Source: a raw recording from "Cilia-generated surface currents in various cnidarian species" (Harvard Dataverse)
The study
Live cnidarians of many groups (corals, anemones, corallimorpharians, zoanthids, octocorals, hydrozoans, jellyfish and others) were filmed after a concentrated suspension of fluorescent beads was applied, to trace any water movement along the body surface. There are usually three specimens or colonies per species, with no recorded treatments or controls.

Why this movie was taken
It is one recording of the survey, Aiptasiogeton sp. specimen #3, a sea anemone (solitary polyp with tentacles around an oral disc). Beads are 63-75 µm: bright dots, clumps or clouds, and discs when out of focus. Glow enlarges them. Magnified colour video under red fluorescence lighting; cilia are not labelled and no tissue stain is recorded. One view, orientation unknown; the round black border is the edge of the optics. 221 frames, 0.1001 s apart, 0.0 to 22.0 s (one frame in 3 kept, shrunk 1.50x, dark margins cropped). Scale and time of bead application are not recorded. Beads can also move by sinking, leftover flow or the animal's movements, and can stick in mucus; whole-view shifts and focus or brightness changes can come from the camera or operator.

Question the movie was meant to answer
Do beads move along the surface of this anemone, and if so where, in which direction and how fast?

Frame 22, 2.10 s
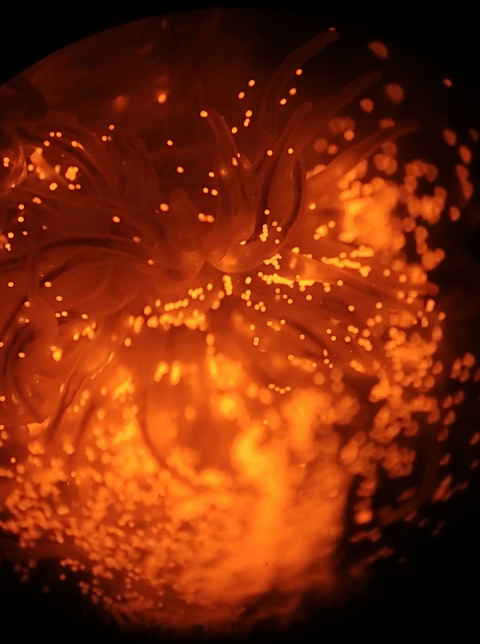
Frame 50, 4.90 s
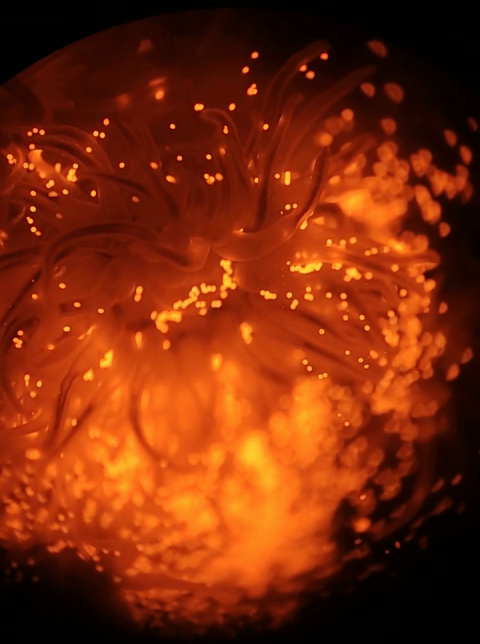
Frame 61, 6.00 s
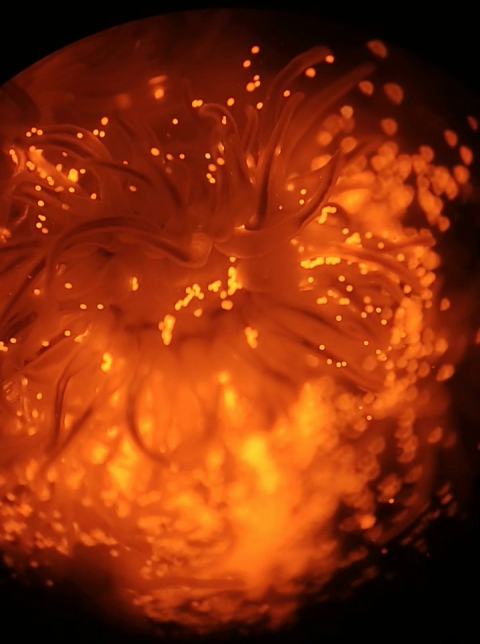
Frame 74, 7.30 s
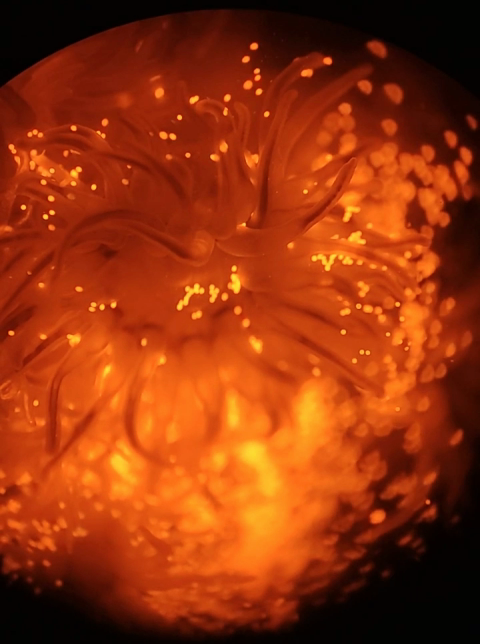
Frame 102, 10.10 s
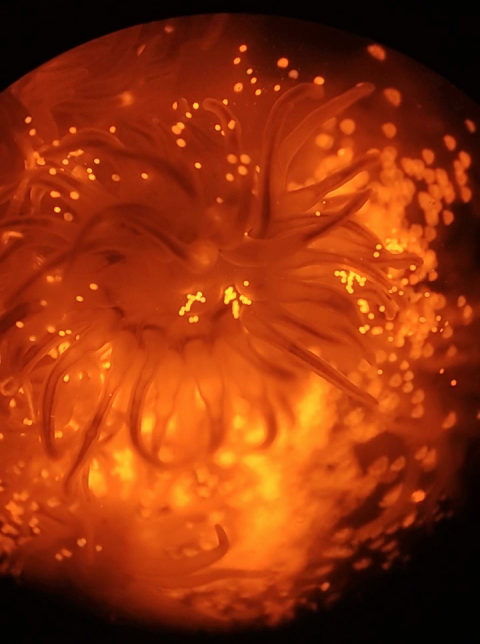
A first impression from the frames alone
Separate beads condense into clusters on several tentacles at once, just as general transport stalls. Seen: at 5.6-6.2 s this flank carries a straight row, a short rod and several separate beads. By 6.9-8.1 s the row has become a branched cluster, the separate beads have gathered into a star, and the rod has changed shape. Outward motion slows at about the same time. Established: cnidarians bind particles in mucus. Inference: a uniform tipward ciliary current should carry beads along or spread them, so convergence suggests a contracting or thickening mucus net. Clumping could then cause the stall by overloading or anchoring the layer, rather than cilia switching off. The notes mention cohesion but not the near-simultaneous condensation or this causal order.

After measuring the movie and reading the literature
Beads clump as flow slows, by coincidence
On one side of this sea anemone drifting beads did bunch together just as they slowed down, but across four recordings slowing and bunching coincided no more often than chance, so the idea that clumps stop the flow is not supported.

First, the tests that came out against the claim or could not be run. If clumps stall the layer, slowing and clumping should go together more than chance allows. Using a rule that the flagged flank passes, they coincide in 60 of 2,624 region-steps over four recordings, against 74 expected if independent; no recording shows an excess. Clumping should also come first. Instead, isolated and touching beads begin slowing together at f52-66 (15.7 to 12.5 and 16.7 to 13.6 px/s; 6 and 7 beads), while the touching fraction is still falling around f60. The tests of mechanism, a mucus label or mucolytic and an animal-free bead control, cannot be run here.

What is seen is real but local. In this flank the touching fraction rises from 0.44 to 0.60 while speed drops from 15.1 to 10.6 px/s. Eleven followed beads draw from 27.7 to 17.5 px apart between f57 and f87. The row branches and the star grows, but the third feature, the rod, loosens. One bead approaches over 2.5 s and then stays locked for 3 s; few other contacts could be followed for long.

The likeliest account, about 60%, is packing. Outward speed already fell towards a nearly still outer heap before the reported interval, and beads were being squeezed along the outward axis by 24% at f37-57 and 15% at f57-72, with little change across it. A current that decelerates gathers its load without a contracting net. Adhesion, from mucus or the beads themselves, is inferred.

Several measurements go against this reading. Touching beads finally slow more than isolated ones (to 6.3 versus 9.2 px/s), as loading would predict, though individual values overlap. Over the full f57-87 interval the squeeze is uncertain (Fxx 0.60-1.04), so modest net shrinkage is allowed. Velocity convergence fades at f58 and f74-82.

Raw-image effects could have produced part of it. Focus sharpens by 35% at the same time, tentacles bend and turn, and one star fragment slides into view along a tentacle edge. The excerpted stills also make gradual change look sudden.

The source paper states that beads adhere and that filming ran until movement ceased or the surface cleared; no clumping analysis was found in the passages read. The nearest opened result, PMC8620232, shows mucus threads gathering beads into rows and slower assemblies in pig airway. What remains new is one local episode without a shown cause. Claims apply to this flank; the coincidence result applies to these four recordings of one species.

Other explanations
(1) Contracting or overloaded mucus net that causes the slowdown: about 12%. For: touching beads end slower, and one bead stays locked. Against: speed drops in isolated beads at the same time; row splits first; squeeze is mainly along one axis at f37-72; coupling is at chance in four recordings.
(2) Mainly focus, unmasking and tentacle rotation: about 20%. For: 35% sharpening at the right time, a star fragment emerging along a tentacle edge, tissue flow turning from outward to downward. Against: gradual 2.5 s approach and 3 s lock of a tracked bead.
(3) Bead-to-bead stickiness without mucus: about 5%. Beads were Tween-coated, washed and near neutral in buoyancy under 1-2 cm water; no animal-free control exists. Clusters pass behind tentacles, so not an air-surface raft.
(4) Cilia slowing on their own: about 3% as a full account of the clumping; not testable here.

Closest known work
Nearest opened: PMC8620232 (passages): in pig trachea, mucus threads gather beads into rows and merge into larger assemblies that collect particles and move more slowly. Same: beads in rows merging into slower assemblies. Different: airway, labelled mucus, minutes. PMC12626907 (opened, passages): cites particles on sponges moving in mucus strands and collecting in clumps; mucus clumped on the Nematostella body but hardly any on its tentacles. PMC13111671 (opened in part): same dataset, no clumping analysis found. PMC13319206 (opened, passages): black coral ciliary flow; no tracer clumping in passages read. PMC9473484 and PMC9060506: search results only. What is left as new: only this single local episode, with no mechanism shown.

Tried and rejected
My first reading that isolated beads slowed at least as much as clumped ones rested on changing membership; with fixed beads it did not hold and was withdrawn. My first reading that beads gathered more before the interval used different beads in each window; the same beads show otherwise and it was withdrawn. My first claim that clumping grows in the other movies was withdrawn: tracked joins versus separations are 54 v 86, 176 v 161 and 195 v 178, and the touching fraction falls from 0.57 to 0.44, stays near 0.5, and falls from 0.51 to 0.22. The first coincidence screen used a threshold and quantised median that would narrowly miss the flagged event at (350,260), so it was replaced by a check, which recovers it. That inner beads were faster at 10 of 11 joins is nearly required by joining and not used. The edge-drift readout in a check failed (zeros) and is not used.

